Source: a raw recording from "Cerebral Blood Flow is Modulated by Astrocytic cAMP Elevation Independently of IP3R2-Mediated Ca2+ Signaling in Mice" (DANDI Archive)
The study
Astrocytes wrap the brain's blood vessels. The authors ask whether raising astrocyte cAMP changes vessel diameter, and whether that needs calcium release through IP3R2. They use bPAC, an adenylyl cyclase that makes cAMP under blue light, expressed in mouse cortical astrocytes.

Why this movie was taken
It is one of many recordings, not chosen for what it shows, and belongs to the control group compared with bPAC mice. Male, 11 weeks, ketamine-xylazine anaesthesia; the file's strain field names an Itpr2 line, but the caption says only control. One-photon macroscope view of somatosensory cortex from above; albumin-mScarlet labels plasma, so surface vessels are bright. Left: fluorescence. Right: smoothed change from the first 18 s, -5% (black) to +5% (white), mid-grey none. Bright lines along both walls mean widening, dark lines narrowing, one of each movement. Blue light: 18.9 to 19.1 s; its camera leak can dim all vessels. Clip 0 to 119.2 s, 150 frames, each averaging 4 raw frames (0.8 s), an excerpt of a longer recording. Small sideways shifts were corrected and broad brightness changes divided out; even brightening of vessels can come from background bleaching. Scale not recorded; view may be rotated or mirrored.

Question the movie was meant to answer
In a control mouse, do surface vessels change diameter after a 200 ms blue-light pulse, and if so which, when and in what direction?

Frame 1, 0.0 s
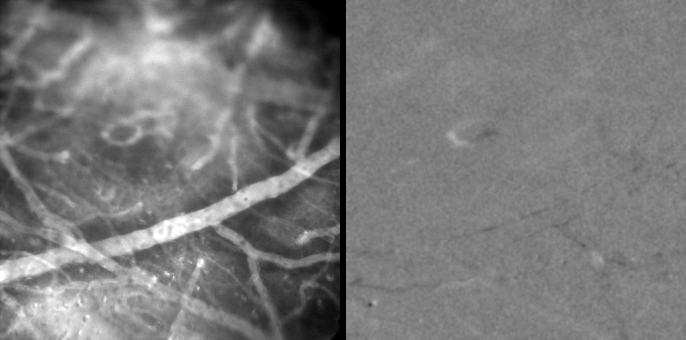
This is the blood supply at the surface of the mouse cortex, where pial vessels run over the brain and send branches down into it. Albumin-mScarlet fills the plasma, so the signal shows the lumen, while the smooth muscle, endothelium and astrocyte endfeet around it are unlabelled. One broad trunk crosses the field, with narrower side branches and a slimmer vessel crossing it. Several branches end abruptly in blunt tips, probably where they dive into or rise from the tissue. The trunk's width and smooth course suggest a vein, but artery and vein are not marked here.

Arteriolar smooth muscle sets diameter by balancing myogenic tone against signals from endothelium, neurons and astrocytes, and veins are more passive. In bPAC mice, blue light would raise astrocyte cAMP. This control tests whether light alone, or spontaneous vasomotion, moves the vessels.

The pulse is still 19 s away, so this is resting state. Parts of both trunk walls, and a branch leaving it, carry faint dark lines, so these lumens are marginally narrower than their 18 s average. A small looped vessel is bright on one side and dark on the other, which indicates displacement rather than a diameter change. Resting tone and position therefore already fluctuate slightly.

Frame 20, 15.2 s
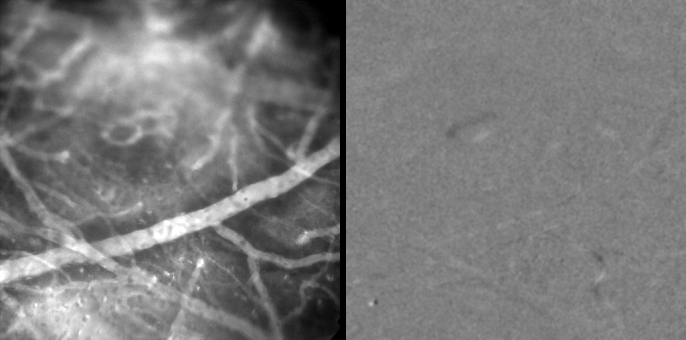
The vessels are still at rest, and their lumens waver slightly around a stable diameter. Until about 8 s, parts of the trunk's walls stay faintly dark. At 12.8 s both walls and the branch leaving the trunk are briefly bright, meaning slightly wider lumens, and by 15.2 s most of that has faded. The swing is small and reverses within seconds, so I read it as baseline fluctuation, not dilation. It could be weak vasomotion, with arteriolar tone altering the pressure that distends a compliant vein, but breathing-related movement or a slight focus change could also give it.

The looped vessel reverses its bright and dark sides, passing through neutral near 8 s. That supports slow tissue displacement; an average taken over this same period makes such a drift appear to flip sign.

With no blue light yet, these fluctuations set the floor: a light response would have to be larger, or last longer, on both walls.

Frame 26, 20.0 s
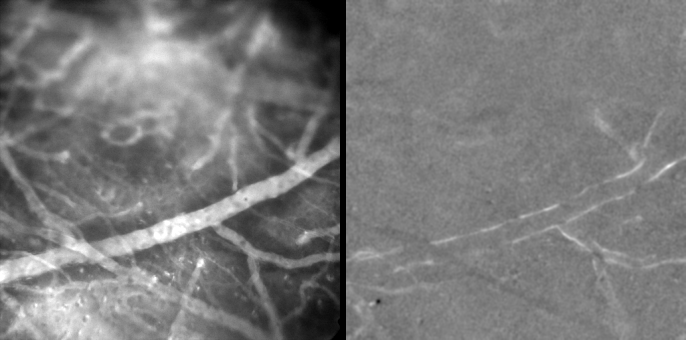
The trunk and its connected branches are now dilating together. Both trunk walls are bright, as are both edges of the forked side branch, and two branches joining the trunk's other side brighten too. By 20.0 s the trunk is about 1.5% and its branches about 3% wider than at rest, roughly three times the earlier baseline swing, so I read it as real widening.

The timing leaves the trigger open. A slight widening shows at 17.6 and 18.4 s, before the light, but it is about the size of the earlier swing. More than half of the widening comes later, as or just after the pulse arrives. In unmodified mice under ketamine-xylazine, blue light alone can relax smooth muscle and widen surface arterioles while sparing veins (PMC5290324). Light may therefore have contributed here, but a spontaneous vasomotor relaxation that happened to coincide is also possible.

The slim vessel crossing the trunk shows no clear widening and looks slightly darker inside, so this is not a uniform optical change. A fast rise confined to one vascular tree suits relaxing arteriolar smooth muscle, which weakens my earlier vein reading. Passive distension of a vein by pressure remains possible.

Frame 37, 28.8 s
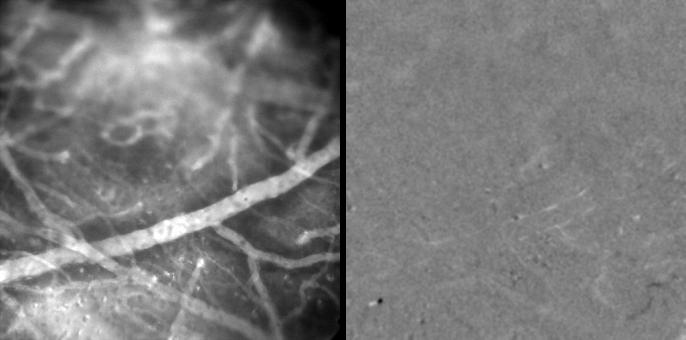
The trunk and its branches have re-constricted, quickly at first and then slowly, so the main dilation was a pulse of a few seconds with a tail. It peaks at 20.8 s, with the trunk about 1.7% and the nearer part of the forked branch about 4% wider than at rest. By 23.2 s most of the trunk's widening is lost. The forked branch keeps about half of its widening, and a weak remainder in both holds until about 27 s, when short paired wall lines are still visible, before it largely fades by 28.8 s.

Smooth muscle tone that recovers in two steps would give this course, and so would slow emptying of a distended vein. The small swing near 12.8 s came about 8 s before the large one, near the 0.1 Hz vasomotion known in cerebral arteries (in rats, PMC12715225), but two unequal swings do not make a rhythm. Spontaneous tone, light or both could have produced the large one.

The slim crossing vessel fluctuates separately, with its lumen darkening most at 25.6 s. Without clear paired wall lines, this could be fewer plasma-filled spaces between red cells or a focus shift, rather than constriction.

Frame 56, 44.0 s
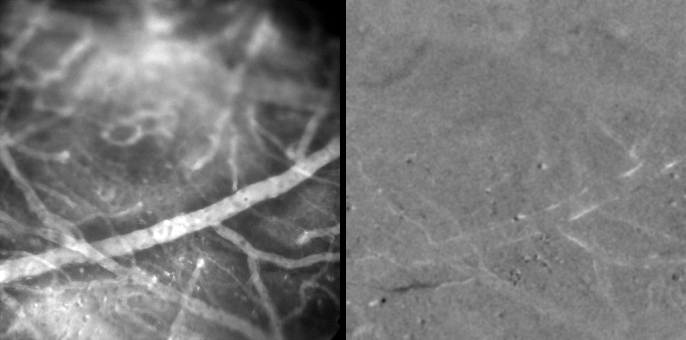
The trunk and its branches relax into a second, slower widening after a quiet spell. The trunk walls are near neutral at 31.2 and 33.6 s. Paired bright lines return at 36.8 s and are clear by 39.2 s. By 44.0 s they persist on the trunk, while the forked branch and the tributaries on the opposite side also brighten. The widening has lasted about 7 s and reaches about 0.8% in the trunk and 1.3% in the branches, half the size of the swing around the pulse or less. Starting about 18 s after the pulse, it looks more like spontaneous arteriolar relaxation, or passive venous distension, than a prompt light response, though one pulse cannot exclude a delayed effect. These vessels can therefore change diameter without a new trigger, but less than they did just after the light.

The slim crossing vessel brightens through its lumen between 30.4 and 33.6 s, its lower part first, then darkens at 36.8 s. A small vessel joining it is bright at that moment but largely dark by 44.0 s. Whole-lumen reversals probably reflect shifting red-cell and plasma content as flow redistributes, rather than diameter, supporting my earlier doubt about constriction.

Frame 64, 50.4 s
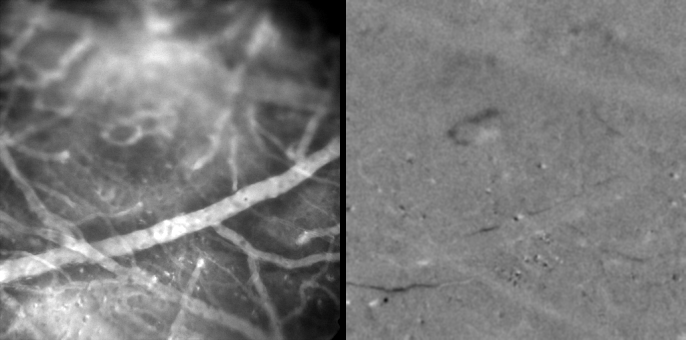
The trunk and its branches lose their second widening and return close to resting diameter. The paired bright wall lines weaken steadily from 44.0 s and are mostly gone by 48.0 s, along with those of the forked branch. This widening lasted about 10 s and decayed over roughly 4 s, slower than the swing around the pulse. Smooth muscle tone probably recovered gradually, or the pressure distending a vein fell, as part of an irregular spontaneous cycle.

By 49.6 to 50.4 s the trunk shows no clear narrowing: one wall is dark along part of its length, while the other is neutral or faintly bright. The looped vessel turns dark and bright in the same orientation from 46.4 s, so the tissue has probably shifted slightly. Faint dark traces on the forked branch and a tributary could be mild constriction or this shift.

The small vessel joining the slim crossing vessel stays dark throughout, so it has lost plasma signal for seconds, through narrowing or denser red-cell filling.

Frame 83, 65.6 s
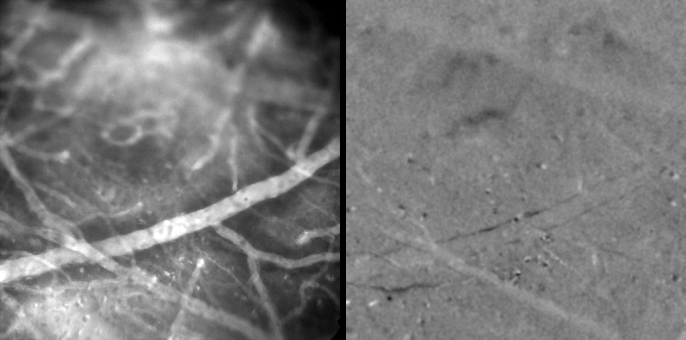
The trunk and its branches hold a mild constricted phase, their lumens slightly below resting diameter after the second widening. From about 52 s to 65 s the trunk is some 0.4–0.8% narrower than at rest and the branches up to about 1.2%, strongest near 60 s. The wall facing the looped vessel carries most of it, with a dark line from 52.8 s that weakens at 57.6 s and is strongest at 60.8 to 63.2 s. The opposite wall stays mostly neutral until a thin dark line appears along part of it at 65.6 s. A pure sideways shift should brighten that wall and would not narrow branches running in other directions, so real narrowing is likely, though the lopsidedness and the still-displaced loop suggest movement contributes. Arteriolar tone may be overshooting as vasomotion swings back, or a vein may be less distended. More than 30 s after the pulse, a link to light is weak.

The slim crossing vessel brightens across its lumen, most at 65.6 s, without clear wall pairs. Its small joining vessel nearly recovers at 63.2 s, then darkens again. Both fit changing plasma and red-cell filling better than dilation or constriction.

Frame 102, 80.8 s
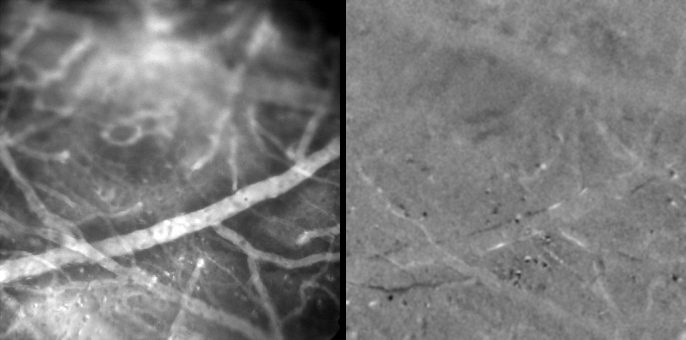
The trunk and its branches relax twice out of the mild narrowing, with a brief return to it in between. From about 67 to 73 s the trunk regains its resting diameter while the branches widen to about 1% above theirs. At 72.0 s the two tributaries opposite the fork brighten, as does the trunk's far wall near their junction. Both trunk and branches are narrow again at 75–77 s, some 0.6% below rest. They then widen once more, most at 80.0 s, when short bright stretches lie on both trunk walls and along the forked branch. Individual walls respond patchily, and the loop-facing wall stays dark over much of its length, so some local movement remains. Yet vessels running in different directions change together, which one shift of the tissue could not produce. Weak vasomotor relaxation, or pressure waves distending a venous tree, fits better. The two swings come about 10 s apart and smaller than the one around the pulse, with no new light to trigger them.

The upper patch of the loop fades while its inner limb begins to darken, so the loop is no longer a clean sign of displacement. The slim crossing vessel stays bright through its lumen until about 73.6 s, then dims, while its small joining vessel remains dark. Neither shows paired wall movement.

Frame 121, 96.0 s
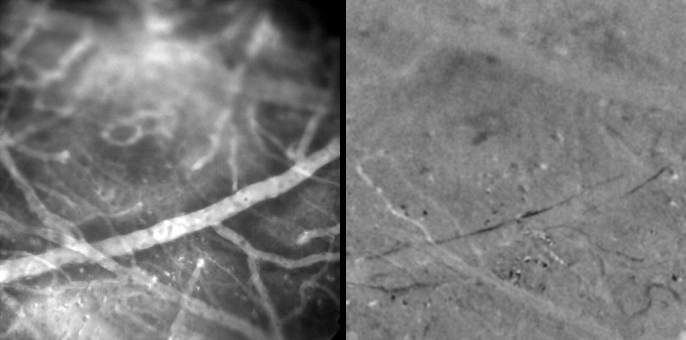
The trunk and its branches narrow again, and the change reads as real, coordinated constriction or loss of distension. The short bright wall stretches at 80.8 s fade by 85.6 s, so that relaxation is over. The branches reach about 1.6% below resting width near 90 s, recover part of it by 93 s and narrow again by 96.0 s, when the trunk is about 0.9% narrow. A dark line persists along the loop-facing wall and is longest and most continuous at 96.0 s. The opposite wall darkens from 91.2 s only beyond the forked branch, where by 96.0 s both walls are dark for a short distance. Elsewhere the change is one-sided, so a small local shift probably adds to the narrowing. The loop's inner limb is now dark without a bright partner, which suggests less plasma signal or a focus change there, not displacement.

Modestly rising arteriolar tone could explain the narrowing, as could falling venous pressure. More than 65 s after the pulse, slow spontaneous drift is likelier than a light response. A winding small vessel beyond the forked branch darkens near 96.0 s, as it did briefly before, probably through changing plasma content.

The upper part of the slim crossing vessel brightens most along the middle of its lumen, without widening, so more plasma signal is likelier than displacement.

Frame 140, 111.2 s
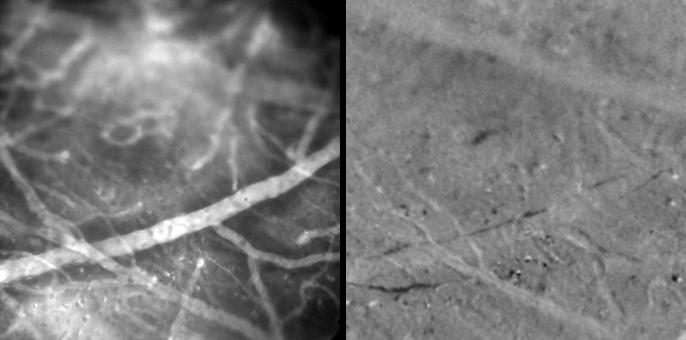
The trunk and its branches relax out of the narrowing and then begin to narrow again, another small swing of the same tree. The dark line on the loop-facing wall thins and breaks up by 100.8 s, and the dark stretch on the far wall beyond the forked branch almost disappears. By 103–104 s the trunk is back at its resting diameter, about 1% wider than at 96.8 s, and the branches are slightly above theirs. From 104.0 to 106.4 s part of the far wall is bright while the loop-facing wall stays partly dark. By about 110 s trunk and branches are again some 0.5% narrow and the dark line has regrown. The lopsided walls and the forked branch's one bright and one dark edge show that local movement is mixed in, but a shared change of width across trunk, branches and tributary supports real tone or pressure changes. The intervals between swings vary, so this is irregular vasomotion at best, and nothing ties it to a pulse 85 s earlier.

A fine vessel joining the slim crossing vessel brightens at 104.0 s, dims at 106.4 s and brightens again at 108.8 s, probably from intermittent red-cell passage changing its plasma content. The small joining vessel darkens further, still without showing whether it narrows or simply holds less plasma.

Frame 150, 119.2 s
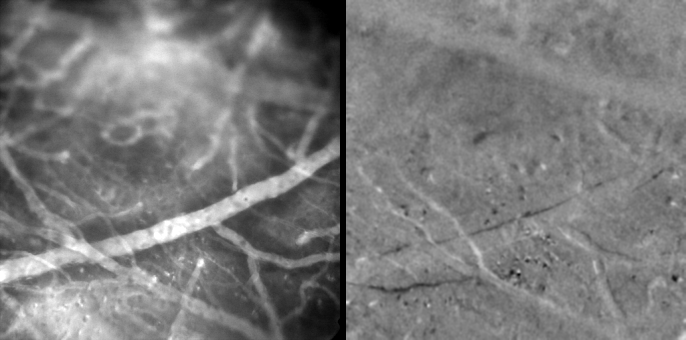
The trunk ends the clip close to its resting diameter, about 0.5% below it, with no late sustained change. The branches briefly return to rest near 113 s, and the whole tree dips by about 0.8% at 116 s before partly recovering, so small shared fluctuations continue to the end. A thin dark line persists along the trunk's loop-facing wall, while the opposite wall stays mostly neutral. The forked branch still has one brighter and one darker edge, so local displacement is mixed with slight narrowing.

The clearest event is in the fine vessel that crosses the trunk to join the slim crossing vessel. It brightens weakly at 112.8 s, dims by 117 s, then brightens along its whole visible length by 119.2 s, repeating its earlier fillings. Such a fast filling probably reflects a plasma-rich stretch with few red cells, though slight dilation cannot be excluded in so narrow a lumen. The small joining vessel stays dark, so filling varies from one small vessel to the next.

Overall, this control shows its largest trunk-and-branch widening within about 2 s of the pulse, after a slight earlier rise, and smaller spontaneous swings for the rest of the clip. A sustained light response is absent, but one pulse cannot separate a brief light effect from coincidence.

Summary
Pial vessels distribute blood across the cortical surface. Arteriolar smooth muscle sets their diameter, while veins mostly follow pressure. Albumin-mScarlet shows the plasma-filled lumen, so paired wall changes report diameter. At rest, the trunk and its connected branches wavered by about half to one percent, with a small reversible widening near 12.8 s. They then widened together, faintly from 17.6 s and mostly after the light, peaking at 20.8 s at about 1.7% in the trunk and 3% in the branches. Most of this was lost by 23.2 s, with a weak tail to about 28 s. A slower widening of half that size or less ran from about 37 to 48 s. The tree then stayed slightly narrow, with further small shared swings: wider near 70 and 80 s, narrower near 90 and 97 s, wider again near 103 s. Local displacement made the walls lopsided but cannot explain width changes shared by differently oriented vessels. Irregular vasomotion probably does, directly in an artery or through pressure in a vein; the trunk's identity remains unsettled. By 119.2 s the trunk was near resting diameter. The slim crossing vessel and its small neighbours changed mainly in plasma content.

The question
The movie answers the question partly. The trunk, its forked branch and the tributaries opposite widened around the pulse, peaking about 2 s after it and lasting only a few seconds. A slight rise at 17.6 and 18.4 s came before the light but was about the size of earlier baseline swings; more than half of the widening followed, and it was the largest change in the clip. Blue light alone can widen arterioles in unmodified mice under ketamine-xylazine (PMC5290324), so a brief light effect is plausible. Against it, the same tree swings repeatedly with no new pulse, though never as far. In another field recorded under the same subject id, neither a 200 ms nor a 3 s pulse gave a clear shared widening, although those measurements were noisier. No sustained dilation or constriction followed. Coincident spontaneous fluctuation and a small, transient light response both remain possible; repeated pulses compared with no-light trials would decide.

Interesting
1. The trunk's tree changed width together throughout, while the slim crossing vessel did not follow it. The two may be different vessel types or have separate tone control. I am fairly sure of the difference and unsure of its cause. Flow direction and a smooth-muscle reporter would identify each vessel, and long recordings without light would test their independence.

2. From about 44 s a small vessel joining the slim one stayed mostly dark, while a fine vessel nearby filled brightly several times, including at 108.8 and 119.2 s. Red cells and plasma may be dividing unevenly between branches. I am moderately sure of the signal, but narrowing could explain the dark vessel. Two-photon line scans of red-cell flux and diameter would separate these.

3. Clustered spots beside the trunk show growing bright–dark pairs from 28.8 to 119.2 s. They may be macrophages that took up labelled albumin. The cluster shows no net shift, which argues against simple drift of the whole group, but the individual shifts are too small to show that cells move; local deformation or changing brightness is possible. My confidence is low. Macrophage labelling with drift-corrected high-resolution imaging would test this.

